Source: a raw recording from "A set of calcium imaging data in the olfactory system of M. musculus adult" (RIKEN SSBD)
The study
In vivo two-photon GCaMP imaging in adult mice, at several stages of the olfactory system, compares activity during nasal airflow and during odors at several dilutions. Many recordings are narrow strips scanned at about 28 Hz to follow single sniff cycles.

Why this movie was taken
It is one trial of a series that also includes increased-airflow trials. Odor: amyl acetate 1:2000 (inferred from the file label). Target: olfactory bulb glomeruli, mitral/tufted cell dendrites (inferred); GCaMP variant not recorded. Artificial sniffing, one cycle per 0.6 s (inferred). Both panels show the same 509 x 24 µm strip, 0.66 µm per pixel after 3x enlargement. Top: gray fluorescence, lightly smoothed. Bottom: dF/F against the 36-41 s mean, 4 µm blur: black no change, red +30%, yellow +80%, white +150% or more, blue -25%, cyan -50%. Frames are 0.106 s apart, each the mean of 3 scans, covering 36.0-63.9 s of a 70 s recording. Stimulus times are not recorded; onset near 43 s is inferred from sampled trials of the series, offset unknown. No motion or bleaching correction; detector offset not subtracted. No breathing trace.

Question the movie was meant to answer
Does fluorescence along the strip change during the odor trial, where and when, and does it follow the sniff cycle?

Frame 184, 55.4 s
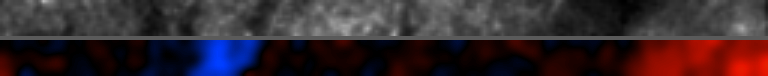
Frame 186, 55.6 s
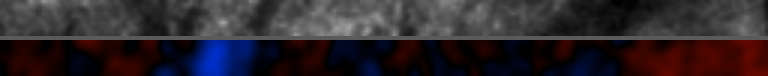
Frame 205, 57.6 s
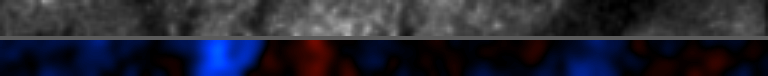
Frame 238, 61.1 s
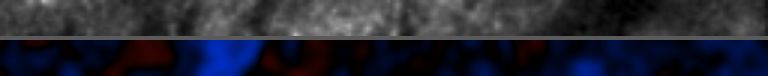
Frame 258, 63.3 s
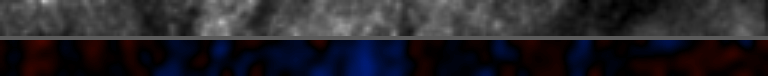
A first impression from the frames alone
Low-calcium state of about 8 s begins just before the far-end odor response stops. Frames: the compact tufts step down between about 54 and 55.4 s. They then stay roughly 10-20% below their pre-odor mean until about 63 s and recover within about half a second. Earlier dips reached a similar depth but lasted 2 s or less. Borders hold still, neighbours do not dim in parallel, and the quick recovery argues against bleaching. Inference: an adapted odor drive may have persisted from about 49 to 54 s and hidden a growing suppression or lost excitability, which emerged as odor began to fall. Alternatives are inhibition from another glomerulus, loss of the spontaneous bursts that raised the reference mean, or chance. The fall starts before the far end's missed pulse, so a simple common offset signal does not fit unless this glomerulus loses odor drive at a higher concentration.

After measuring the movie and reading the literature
Odor-excited glomerulus goes quiet after the odor ends
In one recording, a smell-processing cluster in the mouse olfactory bulb that a 12-second odor had strongly excited then stayed about a quarter below its resting level for about eight seconds, starting about when the odor response elsewhere stopped; why it did so is untested.

The tests that would settle this could not be run: no odor repeat, no blank, no odor-off record, no reference channel. What follows is one odor trial and one airflow trial.

A glomerulus that the odor strongly excites goes quieter afterwards than it was on average before. The compact glomerulus rises about 0.8 over the first seconds, adapts to baseline by about 49 s, then sits near -0.25 until about 63 s. Its one-sniff mean is below -0.15 for 8.0 s; other dips at that level in either trial last 1.5 s or less. A model of pre-odor fluctuation seldom makes such a run, though little data feed it. The depth is less striking: only 2.9 s is unbroken below the earlier minimum. The distinctive feature is a long absence of slow bursts.

Could processing have made it? The reference window contains an up-state, which adds about 3-4% to the depth but cannot create the duration. Averaging three scans and light smoothing cannot make an 8 s state. The gray panel is not clipped there and the dF/F panel agrees. The excerpt ends during recovery, so full recovery is unseen. Drift is negligible and texture preserved.

Two parts of the first reading need correction. The dim odor-excited region also undershoots, to -0.22. And the lead over the far end is not supported: the changepoint is 0.3 s earlier, but that fall is smaller than spontaneous ones.

Which regions undershoot? Of five strongly driven region-trials, four do; of seven weak or undriven ones, none does. The cut was chosen afterwards. The left glomerulus is the cleanest contrast: it undershoots after airflow, which excites it, and not after odor, which does not. Against the rule, the far end is driven hardest and returns to zero. The compact glomerulus shows no long low state after airflow, which drove it only weakly. A post-stimulus undershoot is the best description, about 65%; a chance pause remains at 20-25%. Cause is untested: sensory adaptation, afterhyperpolarization and inhibition all remain.

The hidden-suppression idea gets only a hint. Late in the odor the sniff ripple exceeds pre-odor ripple at matched mean, in 5 of 6 windows against 0 of 5, but 2 of 5 windows before airflow are as large.

The nearest known work is PMC13066794, which reports long-lasting inverted OFF patterns in mouse mitral/tufted glomeruli and discusses suppression after offset. Reduced glutamate often accompanies suppression (PMC8059884). The source paper was not available and may plot these traces. This is a new example of a known kind.

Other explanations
1. Chance long trough in a spontaneously fluctuating glomerulus, or a pause of its bursts unrelated to odor. About 20-25%. For: depth close to earlier dips (longest unbroken stretch below the pre-odor minimum 2.9 s), one trial, end cut off. Against: duration (P of 0.003 or less, optimistic), the dim region in parallel and the airflow trial.

2. Inhibition from another glomerulus starting at offset. About 5-10%. Against: no imaged region rises after odor offset. An unimaged source is possible. In the airflow trial broad stays raised (+0.06), so it is not excluded there.

3. Movement, focus or bleaching. Under 5%. Against: negligible drift, preserved texture, region-specific fall, recovery. A small local focus shift is not fully excluded without a reference channel.

Within the main explanation, sensory adaptation, intrinsic afterhyperpolarization and local inhibition cannot be separated. Smaller left-glomerulus ripple during its undershoot after airflow (0.094 to 0.056) fits less input without proving it.

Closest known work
Nearest: PMC13066794 (opened), Conserved post-odor dynamics, iScience 2026. Same: two-photon GCaMP of mitral/tufted glomerular dendrites in mouse, OFF patterns inverted relative to ON and long-lasting, with suppression of glomeruli after odor offset discussed. Differs: awake, passive 5 s odors, population analysis. What is left as new here is small: one artificial-sniff-resolved example, an undershoot after an airflow step in the same strip, and a suggestive enlarged ripple before offset.

PMC8059884 (opened). Suppressive mitral/tufted calcium responses often accompany reduced glutamate, possibly from sensory adaptation. Differs: window ends 0.5 s after offset.

PMC4585128 (opened). Habituation after 30 s odor, tested by later pulses. Differs: passages read do not describe resting calcium after offset.

PMC13116878 (opened). Resting glomerular calcium varies and depends on airflow and sensory firing; no offset undershoot in the passages read.

PMC3610170 (opened). Offset effects in awake mice can come from sniff bursts. Here the field keeps a steady 0.6 s rhythm.

PMC11908152 (opened). Inhibition-driven non-monotonic concentration responses; not offset in the passages read.

PMC4463813 (listing only). Mitral afterhyperpolarization, a candidate mechanism.

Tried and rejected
- Drift, texture and surround profile: no artefact explanation.
- Field-wide dimming: rejected; in the odor trial left, mid and far are within 0.01 of baseline and broad at -0.03 at 56-60 s.
- An earlier fall than the far end: rejected as evidence; the fall is smaller than spontaneous ones.
- A clearly new depth: rejected; only 2.9 s unbroken below the pre-odor minimum.
- Undershoot unique to the compact glomerulus: rejected by the dim region and the airflow trial.
- Undershoot in every driven region: rejected by the far end.
- Positive control for the ripple measure: far-end odor ripple 0.248 late, 0.015 post; mid region 0.003-0.007.
- Processing: display clipping, gamma, frame averaging and excerpting checked or considered; see full report.

